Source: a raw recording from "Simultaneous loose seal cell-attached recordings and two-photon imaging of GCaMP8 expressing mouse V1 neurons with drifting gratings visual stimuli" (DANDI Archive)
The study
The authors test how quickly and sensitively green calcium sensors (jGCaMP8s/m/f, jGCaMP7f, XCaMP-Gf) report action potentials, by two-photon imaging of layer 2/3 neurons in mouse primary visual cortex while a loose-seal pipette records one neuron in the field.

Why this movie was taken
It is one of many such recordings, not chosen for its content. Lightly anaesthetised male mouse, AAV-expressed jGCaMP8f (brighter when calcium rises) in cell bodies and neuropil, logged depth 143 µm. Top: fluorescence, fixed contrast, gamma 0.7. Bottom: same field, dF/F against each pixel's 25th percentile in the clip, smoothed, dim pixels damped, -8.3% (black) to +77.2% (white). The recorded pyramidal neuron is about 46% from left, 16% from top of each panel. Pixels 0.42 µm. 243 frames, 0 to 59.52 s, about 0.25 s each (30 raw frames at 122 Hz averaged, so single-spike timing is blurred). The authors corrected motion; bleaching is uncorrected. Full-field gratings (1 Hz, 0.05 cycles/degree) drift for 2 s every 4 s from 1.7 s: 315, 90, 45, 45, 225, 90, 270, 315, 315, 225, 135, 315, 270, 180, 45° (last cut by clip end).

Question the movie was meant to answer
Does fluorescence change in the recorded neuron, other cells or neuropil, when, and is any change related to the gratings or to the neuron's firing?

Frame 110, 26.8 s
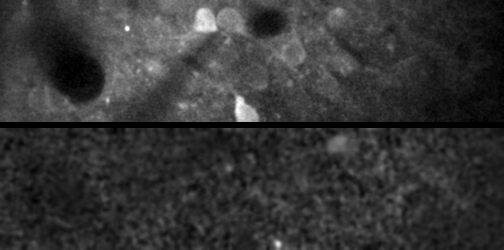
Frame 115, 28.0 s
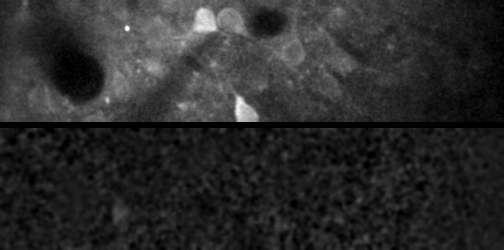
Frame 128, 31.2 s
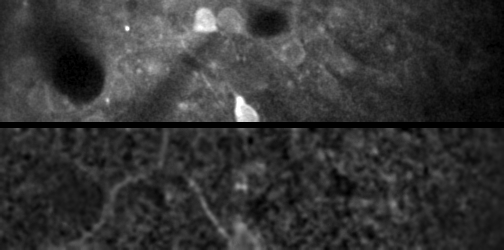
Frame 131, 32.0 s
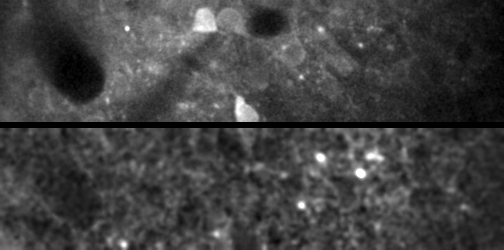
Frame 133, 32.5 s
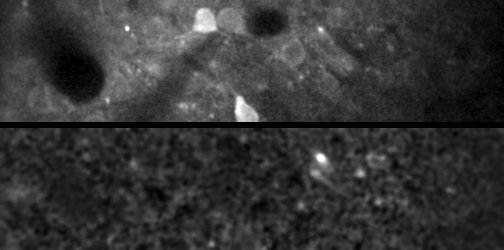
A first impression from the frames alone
The strongest neuropil surge follows a brief axial displacement, so it may be a movement or arousal event coupled to network activation. At 31.2 s long processes appear for a single frame. At 32.0 s the lower-edge soma is darker than its surroundings and a bright edge appears beside the smaller vessel, which suggests tissue moving through focus. Yet neuropil is at its clip maximum and several puncta saturate, at nearly constant positions for at least two frames and with unequal decays, which movement alone does not explain well. The sequence could be a twitch, deep breath or brief lightening of anaesthesia with a brain-state change, coinciding by chance with the end of a 315° grating. The notes mention focus and surge, but not one common cause.

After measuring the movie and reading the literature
Brain activity surge without visible tissue movement
In one recording from a lightly anaesthetised mouse, background calcium signal surged for about a second while tiny spots and a few cells lit up, and no sideways or large focus movement was found, although a very brief or very small one could have been missed.

First, what could not be tested: there is no z-stack, raw-rate frames, LFP or breathing trace, so neither the cause of this event nor a very small or brief axial shift can be settled.

The first reader saw a neuropil surge near 32 s and proposed that the tissue had moved through focus, perhaps in a twitch or arousal. The surge is real: neuropil peaks in frame 131 in all five column bands. At 31.2 s three process segments light for one frame and never again. A left-edge cell follows at 31.7 s, five puncta at 32.0 s, one soma at 32.2 s and another at 33.0 s. It is one event.

The movement is not supported. Lateral shift stays within 0.04 px after the authors' registration. Real focus jumps in rec_15971998 dim thousands of pixels and drop image correlation to 0.39-0.62; here it falls to 0.93. My first dimming test found no dim pixel, but a 16% neuropil rise hides dimming. Repeated with the local rise divided out, frame 131 has 110 of 46,556 dim pixels, the most in the clip. That goes against my reading, as does correlation that stays low (z -4.8) with active pixels masked. Yet the pixels are scattered and none is beyond noise in raw signal, and a surge in a laterally still plane elsewhere gives 427. Blending a real jump into a quiet frame shows that about 20% of one would be seen and 10% might not. So a large, sustained movement is excluded; a movement of 25 ms or a small one is not.

The two cues have simpler causes. The lower soma is not dim; it is decaying from its own event while neuropil brightens around it. The bright edge by the small vessel rises about as much as other neuropil, beside a steady soma.

The surge begins during a 315° grating and peaks 0.27 s after its end. It is the largest of four complete 315° trials (0.110, 0.175, 0.019, 0.066), so the grating probably contributes and the late part varies by trial. In five of five other movies the neuropil maximum falls on a laterally still frame. One jump in rec_15971998 was followed by a surge, while early jumps were not and a similar surge had no comparable jump.

Coherent neuropil fluctuation in lightly anaesthetised V1 is known (PMC5519560), and the source paper passages I read remark on strong neuropil signals without this event. I take it as ordinary population activity, about 75% likely. Whether it was an up state, and whether the puncta belong to one axon, remain untested.

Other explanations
1. Small or very brief axial displacement before or with the event (reader's view), about 10%. For: clip-minimum correlation, still z -4.8 after masking; most relatively dim pixels of the clip, a count that falls between 10% and 20% of a real jump. Against: a still-plane surge elsewhere gives more (427), dim patches are scattered and none is beyond noise in raw signal, and the puncta light and decay in place. Cannot be excluded without a z-stack or raw frames.
2. Arousal, twitch or breath without visible displacement, about 8%. For: one jump-then-surge in rec_15971998. Against: nothing here measures it. Untested.
3. Purely stimulus-driven (315° or offset response), about 6%. Neuropil peaks over four complete 315° trials: 0.110, 0.175, 0.019, 0.066; the first is also late (+1.99 s), so a grating contribution is likely and tuning is not excluded with four trials.
4. Additive light or detector artefact, about 1%. A 2.6-unit intercept and a 2-unit vessel rise fit scattered light, but the change scales with brightness and is locally sharp.
Puncta: one bursting axon or several elements is unresolved. Outside the event |r| is at most 0.11 between five puncta, with isolated events at different frames (18, 149).

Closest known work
Nearest: PMC5519560 (opened by keyword). Same: mouse V1 layer 2/3, gratings, light isoflurane, neuropil that fluctuates coherently over at least 200 µm independently of the stimulus, more so under light anaesthesia. Differs: OGB and GCaMP6s, averaged correlations, no resolved puncta in a single event. Left as new: only a single anecdotal sequence of processes, puncta and somata, seen once.
PMC7318612 (opened by keyword): z-motion changes intensity of bouton-sized structures and is measured from dye-filled vessels in awake mice; it is the test missing here.
PMC8632658 (opened by keyword): two-photon imaging with LFP in barrel cortex; no matching event in the passages read.
PMC7835516, PMC5658067 (abstracts only): isoflurane burst suppression and slow calcium waves in rat. Kerr et al. 2005, cited in PMC5519560, was not opened.

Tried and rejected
Could the processing have produced it? The dF/F percentile baseline, damping and display range make puncta look saturated and a steady soma look dark beside brightened neuropil. Averaging 30 raw frames and 1-px smoothing could hide a movement of about 25 ms, and the authors' registration removes lateral shift before we see it, so absence of lateral shift means only absence after correction. The excerpt limits the comparison to one minute. The neuropil peak and puncta themselves are in the undivided top panel, over several frames, so they are not display products.
Rejected tests: the uncorrected 'no pixel dims' count, replaced by the normalised one; drift projection (frames 128-133 within 0.08 of clip drift, noise 0.054; confounded by bleaching); dot amplitude (clipped; fit failed in some frames); tile test in rec_15971998, used only as a positive control since its plane settles later.

